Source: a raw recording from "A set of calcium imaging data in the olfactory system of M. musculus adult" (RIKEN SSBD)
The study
In vivo two-photon GCaMP imaging at several levels of the adult mouse olfactory system, comparing activity during nasal airflow (natural breathing, artificial sniffing or continuous flow) and during odors at several dilutions.

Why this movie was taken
It is one of a series pairing two odors (valeraldehyde, benzaldehyde) with periodic or continuous airflow; at least two recordings share this caption. It shows olfactory bulb mitral/tufted cells, probably their dendrites in glomeruli (inferred), with GCaMP (variant not recorded; brighter when calcium rises). Odor valeraldehyde 1:100 and periodic airflow, one artificial sniff per 0.6 s, are inferred from file labels, the sniff timing also from the series' signals. No stimulus trace exists; odor onset near 54 s is inferred from other trials, offset unknown. Both panels show the same 509 x 24 µm strip, 0.66 µm per pixel. Top: gray fluorescence, lightly smoothed. Bottom: dF/F against the 47-52 s mean, blurred 4 µm: black no change, red +30%, yellow +80%, white +150% or more, blue -25%, cyan -50%. 207 frames, 0.106 s apart, each the mean of 3 scans, cover 47.0-68.8 s of a 76 s recording. No motion or bleaching correction; detector offset not subtracted.

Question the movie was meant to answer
Does calcium signal in this strip change with sniff cycles or around odor delivery, and if so where, when and in which direction?

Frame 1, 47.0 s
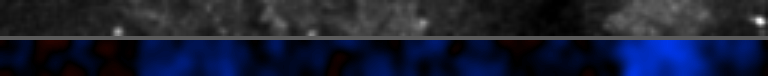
Mitral and tufted cells, the output neurons of the olfactory bulb, are being filmed through GCaMP, which brightens as their calcium rises. Each sends a main dendrite into a glomerulus, where the axons of sensory neurons expressing one odorant receptor release glutamate onto it, while local interneurons inhibit both partners. In other work, airflow alone can also drive some sensory neurons, partly through mechanical sensitivity, so glomeruli may follow each sniff without added odor [PMC13116878]. The experiment asks how this airflow rhythm, here probably one sniff per 0.6 s, combines with valeraldehyde input, expected near 54 s.

The broad, diffusely fluorescent patch near one end of the strip is about 65 µm wide, a size that fits a glomerulus packed with dendrites. The small bright spots could be single processes or cell bodies cut in section; the dark gap beside the patch holds little labelled neuropil.

Before the expected odor, this patch has low calcium, roughly 20% below its own 47–52 s average, while a territory toward the other end dips only weakly and the rest lies near average. Because that average includes any sniff peaks, the glomerulus is probably caught between airflow-driven responses. Active inhibition or slow drift could also lower it, and one frame cannot establish a rhythm.

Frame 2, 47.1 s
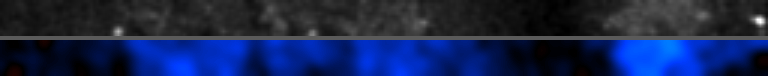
Calcium is falling across much of the strip at once, as though many mitral and tufted dendrites were losing a shared excitatory drive. The glomerulus near one end sinks further, to roughly 30% or more below its average. The middle territories, near average 0.1 s ago, now join the territory toward the other end at about 15–25% below, and their neuropil dims in the fluorescence too.

The likely process is the trough of a sniff response: glutamate release from sensory axons wanes, calcium channels close, and pumps and exchangers clear the dendrites while GCaMP releases its calcium. Inhibition by glomerular interneurons could hasten this.

The fall is fast for GCaMP, so a small shift in focus could contribute. Labelled neuropil at the far end staying near average argues against a uniform brightness loss; the sparsely labelled gap says less, because uncorrected detector offset mutes its changes. A recovery within the next sniff would support the airflow explanation.

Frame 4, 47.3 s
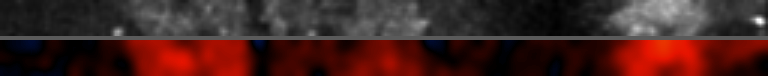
Calcium rebounds in the dendrites within about 0.2 s, as expected if a new sniff has driven the sensory axons to release glutamate. The glomerulus near one end leads: by 47.2 s it is already above average, while the territory toward the other end has only returned to near average and the middle neuropil is still low. By 47.3 s the two outer regions reach roughly 20–25% above average and the middle rises more modestly.

This recovery supports the airflow explanation, before the expected odor. The regional delays and sharp borders, with the far end and sparse gap staying near average, make a focus shift less likely. The territory toward the other end now stands out as a block about 80 µm wide, probably a second glomerulus. Differences in receptor sensitivity, input strength or local inhibition could set each region's timing and size, but one rise cannot separate these or prove a rhythm.

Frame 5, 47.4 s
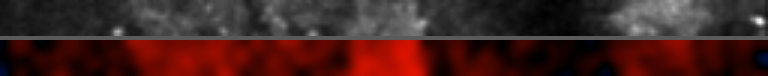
The glomeruli are passing through the sniff at different phases: a middle group of dendrites gains calcium while its neighbours are already losing theirs. The first glomerulus to rise falls from roughly 25% above average to about half that, and the territory toward the other end declines more slightly. Between them, a block about 50 µm wide climbs to roughly 25% above average. Its sharp borders match a patch of brighter neuropil, so it is probably a third glomerulus. The middle is therefore not one region as I treated it earlier, since the neuropil beside this block stays only weakly raised.

These opposite changes within 0.1 s argue against a common focus or brightness shift, though local movement could exaggerate the rapid fall. In other work, glomeruli prefer different sniff phases. Here, later sensory input or early inhibition that delays mitral and tufted firing could explain the lag. Later cycles must show whether this order repeats.

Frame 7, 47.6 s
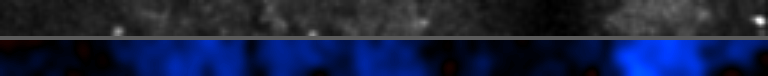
The mitral and tufted dendrites return to low calcium, completing one sniff-like cycle before the expected odor. The first glomerulus to rise also falls first: at 47.5 s it is already about 10% below average while the other two remain slightly above it, and by 47.6 s it reaches roughly 25% below. The other two and the neuropil between them then drop together to about 10–15% below.

The first glomerulus is back near its 47.0 s level, which fits one sniff per 0.6 s, though a single cycle cannot prove a rhythm. Its lead on both rise and fall suggests earlier sensory input, or inhibition that ends its response sooner. The third glomerulus peaked about 0.1 s after the second and stays a little higher than it at 47.5 s, so it lags both neighbours.

Sensory glutamate release has probably waned, letting calcium clear. "Below average" need not mean below rest, because the reference includes peaks. The fall is fast for GCaMP, so some movement may add to it, but the staggered timing argues against movement alone.

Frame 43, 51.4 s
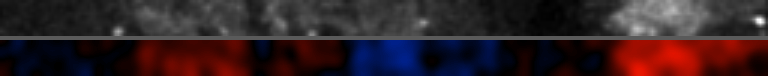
The mitral and tufted dendrites keep the same sniff-locked sequence almost four seconds later, still before the expected odor. In the latest cycle the first glomerulus is already raised at 50.8 s while the others are low. The second joins at 50.9 s, and the third peaks at 51.0 s as the first declines. The first bottoms out at 51.2 s, the other two at 51.3 s. By 51.4 s the first is about 25% above average and the second modestly raised, while the third is still below. The 0.6 s spacing and similar peaks and troughs suggest a stable airflow-driven state.

The third glomerulus again lags both neighbours on the rise. A repeating order probably reflects each glomerulus's own receptor sensitivity and local inhibition, and makes chance fluctuation unlikely. Sniff-locked tissue movement could still contribute, but would not easily raise one glomerulus while lowering its neighbour.

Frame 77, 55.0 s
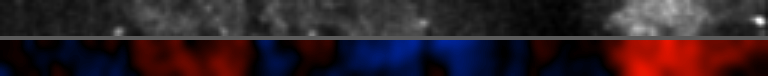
Around the expected arrival of valeraldehyde, the mitral and tufted dendrites are still paced mainly by airflow, with no clear odor response. The frames at 51.4 and 55.0 s, about six sniffs apart, show nearly the same state: the first glomerulus is roughly 25% above average, the second modestly raised and the third below. In the latest cycle the first two peak at 54.5 s and the third at 54.6 s, then the first bottoms out at 54.8 s and the others at 54.9 s, so the order persists.

The second and third dip to 20–25% below average, within the range of their earlier troughs, so there is no sign yet of odor-driven inhibition either. Odor may not yet have reached the receptors, or these glomeruli may be poorly tuned to it.

The far-end neuropil also rises weakly at 54.5–54.6 s, so its earlier steadiness is weaker evidence against shared movement than I suggested; the staggered timing remains stronger.

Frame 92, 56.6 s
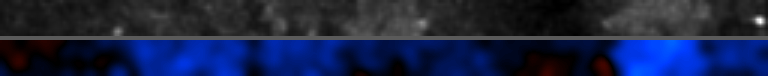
The mitral and tufted dendrites still follow airflow, and about 2.5 s after the expected onset of valeraldehyde no response beyond the sniff rhythm is clear. The first glomerulus is about 25% above average at 55.0 s and about 25% below at 56.6 s only because these moments catch different sniff phases.

In the latest cycle all three glomeruli are lowest at 56.1 s. The first rebounds by 56.2 s, and it and the second peak at 56.3 s, the third at 56.4 s, each roughly 20–25% above average, as in earlier sniffs. Calcium rises within about 0.2 s, as expected for a brisk volley of glutamate, and falls over about 0.3 s as drive wanes.

The third remains slightly raised at 56.5 s, when the second is near average, so its lag extends to the fall. Later input or slower-ending drive could explain this. The receptors here may respond poorly to valeraldehyde, or odor and inhibition may roughly cancel; delayed delivery also remains possible.

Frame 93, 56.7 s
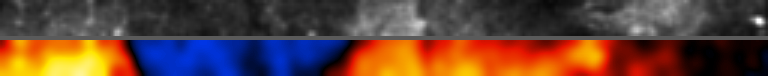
Several groups of mitral and tufted dendrites abruptly break from the airflow rhythm, probably because valeraldehyde has begun driving their sensory axons. Within about 0.1 s, far-end neuropil that barely followed the sniffs jumps from near average to about 70% above it, and past 100% in places. The third glomerulus goes from slightly below average to about 50–60% above, although it is normally still low at this sniff phase, and the tissue between it and the first glomerulus rises by about 45–50%.

The response is selective: the second glomerulus and adjoining neuropil stay 10–20% below average, in their usual trough or perhaps inhibited, and the first has only begun a rebound of its usual size. Receptor tuning probably separates these groups. Bright spots hold their positions and rises border sharply on depressed tissue, so movement is unlikely to explain it all, though a focus shift could contribute to so fast a change.

My suggestion of poor tuning now looks wrong for the third glomerulus, and delayed delivery gains support. The sparse gap's rise may include out-of-focus signal. Later sniffs must show whether this persists.

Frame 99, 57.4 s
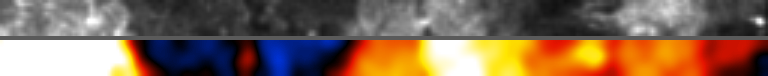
Valeraldehyde, probably now well into the nasal airflow, is driving some mitral and tufted dendrites far beyond their airflow response, while the sniff rhythm still shapes them. The far-end neuropil reaches about 150% above average by 56.8 s and dips only slightly at 57.3 s. A block about 40 µm wide beside the third glomerulus also reaches that level, sags to roughly 75–80% at 57.3 s, then recovers by 57.4 s. Sensory glutamate probably returns each sniff before calcium has cleared, leaving a raised floor.

This block brightens as sharply bordered neuropil, so it is probably a fourth glomerulus; I was wrong to treat its tissue as merely weakly responsive or part of the sparse gap.

The first glomerulus now peaks near 60%, more than double its airflow response, so it too probably receives odor drive, but it still falls slightly below average between sniffs. The second reaches only about 25–30% and, at 57.4 s, stays low as the first rebounds, while neuropil beside it barely passes average. Weak tuning or lateral inhibition could explain this; the staggered, selective changes make a focus shift an unlikely sole cause.

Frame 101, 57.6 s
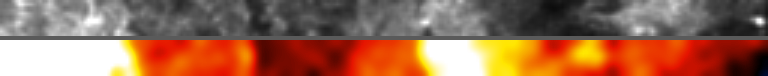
The second glomerulus still responds to the sniff during the odor, but later than before. Its mitral and tufted dendrites jump from slightly below average to roughly 25–30% above by 57.5 s, and are still climbing at 57.6 s, to about 40%. By then the first and third glomeruli have passed their peaks at about 57.5 s and are falling. Before the odor response, the second peaked with the first and ahead of the third, so the order has changed.

Probably valeraldehyde drives the third earlier in the sniff, while lateral inhibition from strongly active neighbours holds the second back until excitation overcomes it. Slower odor input to its own receptors could also delay it. The low calcium I noted in the second at 57.4 s was therefore lateness, not a failed response.

The adjoining neuropil recovers only to about 15% above average, while the far end and the fourth glomerulus's core remain near or beyond 150%, the top of the display range, which hides any sniff modulation there.

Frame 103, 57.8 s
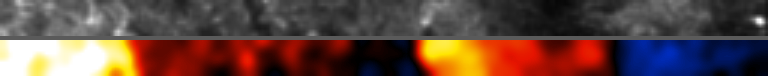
The mitral and tufted dendrites are coming off the crest of a sniff, and how far each glomerulus falls shows how much odor drive lies under its airflow rhythm. The first glomerulus drops from roughly 35–40% above average to only about 13% below, shallower than its usual trough of 25–30%, though it may not have bottomed. Together with its heightened crests, this suggests that valeraldehyde drives it in brisk pulses that mostly clear between sniffs. The third falls just as fast but only to about average, well above its pre-odor troughs, though it too may not have bottomed.

The second glomerulus holds its peak through 57.7 s while these two fall, then drops to about 15%. Its lag therefore covers the whole response, which fits delayed excitation, by inhibition or slower odor input.

The fourth glomerulus's core sinks to roughly 70%, and parts of the far end dip below the 150% ceiling, so airflow or pulsed odor still modulates both. Sensory glutamate has probably waned, but calcium or continuing odor input maintains a high floor. The sparse gap stays about 10–30% raised right up to the depressed first glomerulus, so its signal is unlikely to be spillover from there.

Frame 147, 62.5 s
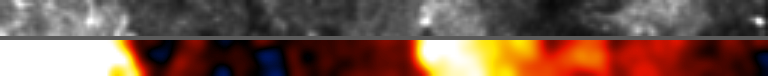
Eight seconds or so after the expected onset, and about six after the visible one, the mitral and tufted dendrites have settled into a persistent, sniff-modulated odor pattern: strong responders stay strong while the second glomerulus is increasingly suppressed. The fourth glomerulus's core still reaches about 150% above average at its crest, and the far end troughs near 115%, so valeraldehyde is probably still arriving without marked adaptation there.

The second glomerulus loses height sniff by sniff and now reaches only about 5–10% above average, against 40% early in the odor and about 20% with airflow alone. It bottoms at 62.1 s, while the first and third are already rising, and recovers only as they decline. Slower odor input alone would not readily reduce its airflow response, so lateral inhibition gains support, though receptor adaptation remains possible.

The first still swings from about 15% below to nearly 60% above. The third peaks near 45% but now drops about 15% below, so the raised floor I described at 57.8 s was not lasting or had not bottomed.

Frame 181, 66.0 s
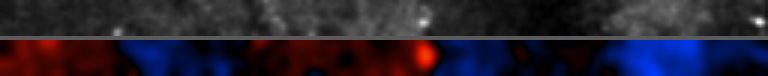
The mitral and tufted dendrites lose their strong odor response from about 62.7 s, so valeraldehyde probably stopped reaching the receptors then. Far-end neuropil falls from about 150% above average to about 40% by 63.1 s and 5–10% by 66.0 s, and the fourth glomerulus drops to average by 63.2 s, then slightly below. Only a spot about 12 µm wide on its border with the third stays raised, decaying smoothly to at most 40% by 66.0 s, as expected of a cell body or process clearing calcium slowly.

The first and third glomeruli overshoot downward: by 63.3 s they lie 37–40% below average, having nearly skipped a sniff response, while neuropil beside the second briefly peaks about 15% above, perhaps released from inhibition. Sniff peaks then regrow, and by 66.0 s all three come back to about average.

The first, second and third again peak in that order, at about 65.8, 65.9 and 65.9–66.0 s. Because the second's lag disappears with the odor, odor-driven inhibition gains support over lasting receptor adaptation as its cause. Troughs remain deep, about 35% below average in the first and 30% in the others. Fading inhibition or sensory adaptation explains regrowing peaks better than bleaching, though focus drift could lower the baseline.

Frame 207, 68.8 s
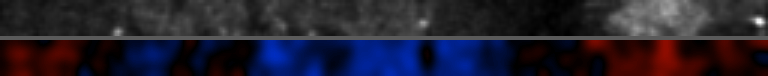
The mitral and tufted dendrites are returning toward their pre-odor, airflow-paced state, with recovery uneven between glomeruli. The opposite patterns at 66.0 and 68.8 s are only different sniff phases. In the latest cycle the first and second glomeruli peak at 68.3 s and the third at 68.4 s. The first is lowest at 68.6 s and the others at 68.7 s, before the first leads again at 68.8 s. This is the pre-odor order, so the sniff timing of sensory input and inhibition probably outlasts the odor unchanged.

The third has regained its former peak, nearly 25% above average, and its former trough, but the first reaches only about 10% and the second about 5%. Bleaching would not reverse, so fading adaptation or inhibition better explains the regained peaks. The first and second still trough about 5–10 points deeper than before the odor, which leaves lasting suppression or slow drift possible there.

The bright spot beside the third no longer stands apart, so its extra calcium has probably cleared. The fourth glomerulus stays about 10% low with little modulation, while far-end neuropil remains slightly raised, perhaps from residual odor drive.

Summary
Mitral and tufted dendrites carry two superimposed inputs here: an airflow rhythm and a selective odor drive. From 47.0 s, three probable glomeruli gain and lose calcium about every 0.6 s, as if each sniff makes sensory axons release glutamate that then wanes. The first leads and the third lags, so receptor sensitivity or local inhibition probably gives each its phase. In a companion recording with continuous airflow this rhythm is absent before odor.

At 56.7 s, valeraldehyde probably reaches the receptors. Far-end neuropil and a fourth glomerulus, both barely following airflow, soon reach 150% above average. The first and third more than double their sniff peaks, the third moving earlier, while the second lags and then weakens sniff by sniff, by lateral inhibition or fading input.

The kymograph, from sparse neuropil beside the fourth glomerulus, shows about ten pulses on a raised floor, ending near 62.6 s with a weak tail to about 63.5 s. The first and third then fall 37–40% below average before their sniff responses regrow. By 66.0 s the airflow order has returned, with amplitudes still uneven at 68.8 s.

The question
The movie answers clearly that calcium changes with sniffs and during a probable odor period, but only partly what causes each change. Before odor, three glomeruli swing about 20–25% either side of average: troughs at 47.1 and 47.7 s, peaks between them, repeated near 51, 54.5 and 56.3 s. At 56.6 s the strip is still in its airflow state; from 56.7 s the far end, fourth glomerulus and sparse neuropil rise strongly until about 62.6 s. The first then swings between nearly 60% above and about 15% below average. The second is reduced by 62.5 s. In a repeat the same pattern starts at 54.6 s and also lasts about 6 s, so the later start here is probably delivery timing. With benzaldehyde the sparse neuropil stays flat and the third glomerulus is suppressed, which supports odor as the cause. No stimulus trace confirms it; movement within the image plane is too small to explain the changes, but focus is unchecked.

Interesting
1. Airflow and odor sensitivity separate. Sparse neuropil shows only a 2–3% rhythm before 56.7 s but pulses strongly during odor. In the companion recording with continuous airflow, valeraldehyde still evokes 0.6 s pulses, so the odor itself is probably delivered in pulses. I am fairly confident of the pattern, less of the cause. Truly constant odor in continuous airflow should abolish the pulses, and an odor sensor in the nose with sensory-axon imaging would test their origin.

2. The second glomerulus lags early in the odor, then weakens, and regains its timing afterward; a repeat trial shows the same. This could be lateral inhibition from strongly driven neighbours, but other work finds strong lateral inhibition scarce [PMC6367436] and the timing of glutamate input itself diverse [PMC8059884], so confidence is low to moderate. Lower dilutions and local blockade of GABA receptors, alongside axon imaging, would separate these.

3. After odor, the first and third glomeruli nearly skip a sniff, then regain height, the third fully; the fourth stays about 10% low at 68.8 s. The repeat shows this too, and the third also dips under continuous airflow, so sniffing is not required there. Inhibition or sensory adaptation could explain it; I am fairly confident of the dip, not of its cause. Longer recordings with a calcium-insensitive reference dye and axon imaging would test this.

